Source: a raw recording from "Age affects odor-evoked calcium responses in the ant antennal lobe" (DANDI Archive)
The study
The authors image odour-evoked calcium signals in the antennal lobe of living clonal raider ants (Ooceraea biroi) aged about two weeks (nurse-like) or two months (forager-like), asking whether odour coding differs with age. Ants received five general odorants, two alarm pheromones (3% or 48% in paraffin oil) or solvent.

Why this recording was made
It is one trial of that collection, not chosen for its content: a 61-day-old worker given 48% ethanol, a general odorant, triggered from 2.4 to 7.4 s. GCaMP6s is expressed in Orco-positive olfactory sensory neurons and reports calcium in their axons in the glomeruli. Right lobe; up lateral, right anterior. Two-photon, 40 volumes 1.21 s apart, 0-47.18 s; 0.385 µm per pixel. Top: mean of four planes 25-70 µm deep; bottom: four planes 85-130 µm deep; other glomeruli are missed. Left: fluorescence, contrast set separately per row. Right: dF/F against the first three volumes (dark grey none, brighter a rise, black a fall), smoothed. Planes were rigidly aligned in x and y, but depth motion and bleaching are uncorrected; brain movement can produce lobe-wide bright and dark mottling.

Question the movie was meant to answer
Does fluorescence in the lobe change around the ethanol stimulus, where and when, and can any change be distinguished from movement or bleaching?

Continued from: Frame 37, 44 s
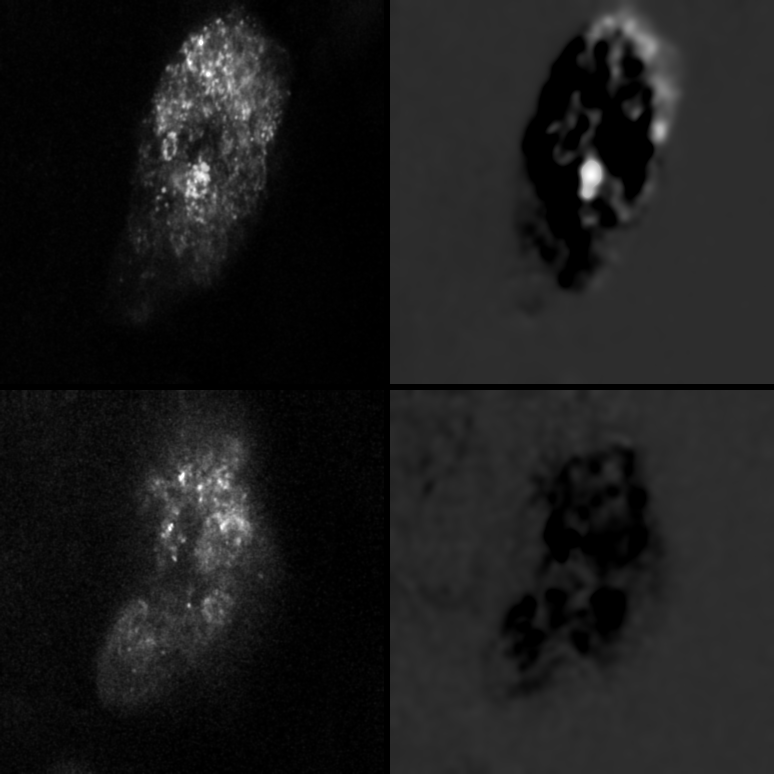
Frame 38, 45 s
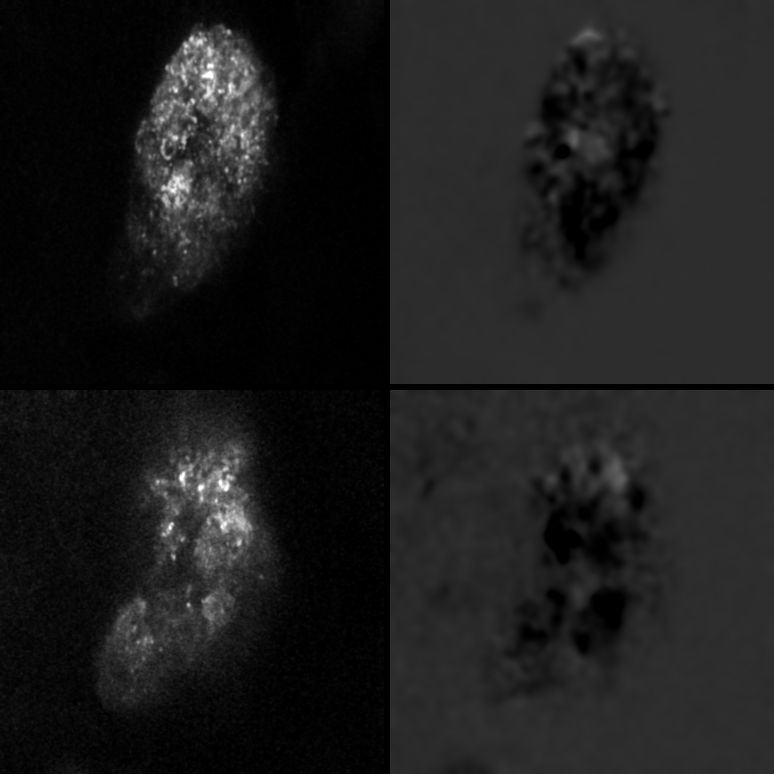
The shallow lobe completes its recoil toward the posterior, and this settles the question left open at 44 s: the compact bright glomerulus was not showing a calcium response. It stays bright in fluorescence but moves back to its earlier place beside the axonal ring, and its strong dF/F rise disappears in that one volume. The rise along the anterior-lateral rim goes too, leaving only a faint trace at the lateral tip. The ring itself hardly moves, so the shallow tissue had recoiled unevenly, or its planes caught different moments.

In the deep lobe, the lateral axon terminals brighten again about 37 s after ethanol offset, edging above baseline at their anterior side. The small medial glomerulus changes from ring back to cap as this happens, so leftover depth motion is the likelier cause, although spontaneous firing could add to it. Deficits persist medial to the cluster, in the medial glomeruli and in the medial shallow lobe, probably from incomplete return plus bleaching.

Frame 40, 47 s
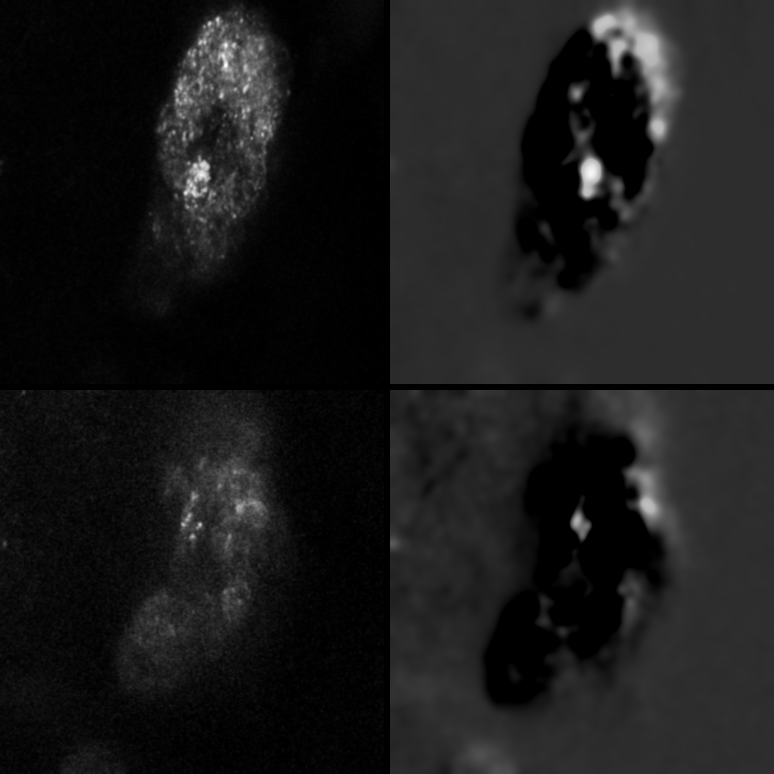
The antennal lobe lurches again toward the anterior and lateral, about 40 s after ethanol offset, repeating the 42 s movement to within about 1 µm. It is almost still at 46 s, with only the deep deficits widening, then shifts roughly 7 µm within one volume. The compact shallow glomerulus, deep puncta column, small medial ring and large medial-posterior glomerulus travel together, with dF/F rises along the leading edge and at the compact glomerulus's new site. The axonal ring disappears and the lateral terminals lose their bright puncta, so depth changes too. A faint structure medial to the lobe also shifts laterally and brightens, suggesting wider brain movement, probably from muscle contraction or struggling.

These late changes are movement, but they do not cancel the earlier signals. The beaded threads outside the lobe lit up during ethanol, faded by about 16 s and never returned, despite all the later shifts, so they are the trial's clearest stimulus-timed change. The shallow posterior and lateral patches probably responded too. The deep lateral terminals remain ambiguous, because similar though smaller rises recurred long afterwards alongside displacement. Bleaching explains none of the rapid reversals.

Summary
Olfactory neurons in the ant's antenna send axons into antennal-lobe glomeruli. Odour-driven spikes should raise calcium there, making GCaMP6s brighter in the glomeruli whose receptors detect the odour. At rest (0 s), densely packed terminals filled the shallow lobe and separated into distinct glomeruli deeper down. During the ethanol pulse, beaded threads outside the lobe lit up at 5 s, held about four times their resting signal from 6 to 10 s and faded by about 16 s. Small lateral and posterior patches of shallow sensory axons rose 25-50% at 7-10 s and declined afterwards. The deep lateral terminals dimmed at 5 s, probably through displacement, then peaked at 29% above rest near 8 s and were at or below rest by 15 s. They rose again, by 16% or less, at 18, 25, 28, 30, 36 and 40 s, between falls that often blurred the terminals. Deep glomeruli dimmed together at 29 s and 41 s. The whole lobe lurched about 7 µm anteriorly and 4 µm laterally at 42 s, recoiled by 45 s and lurched again at 47 s. Muscle activity probably moved the brain, though no muscle was imaged.

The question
The movie answers this largely yes, with limits. The threads show a stimulus-timed rise that keeps its outline, ignores the deep terminals' displacement and never recurs; the same beads lit up at the same time in a second ethanol trial from this ant. Bleaching can only dim, so it cannot produce this. The shallow patches probably carry a sensory response: they repeat at the same sites in that second trial, and the most posterior interior patch does not follow the later depth shifts, but some lateral ones partly do. The deep lateral rise overlaps the stimulus, yet smaller rises recur without odour, so calcium and movement cannot be separated there. The 42 and 47 s changes are clearly motion. No solvent trial was compared, so a response to airflow or handling is not excluded.

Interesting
1. The lobe moved to nearly the same place at 42 and 47 s. One motor action, such as swallowing or an antennal muscle contraction, may have pulled the brain twice. The repeated movement is clear; its cause is a guess. Simultaneous video or electromyography of mouthparts and antennae, with a calcium-insensitive marker, could test it.

2. The small medial glomerulus alternated between ring and cap. Its sensory terminals may form an outer shell that different depths cut differently. I am moderately confident. A finely spaced stack with synaptic and projection-neuron labels would show its structure.

3. The beaded threads responded before and more strongly than the glomeruli. They could be Orco-positive axons running outside the lobe, or other neurites that happen to express GCaMP6s and are driven by the odour. A stimulus-timed, fourfold rise with fixed beads makes autofluorescent tracheae unlikely, but my confidence in their identity is low. Staining for GCaMP and Orco in the same brain, tracing the threads to their cell bodies, and solvent trials would separate these.

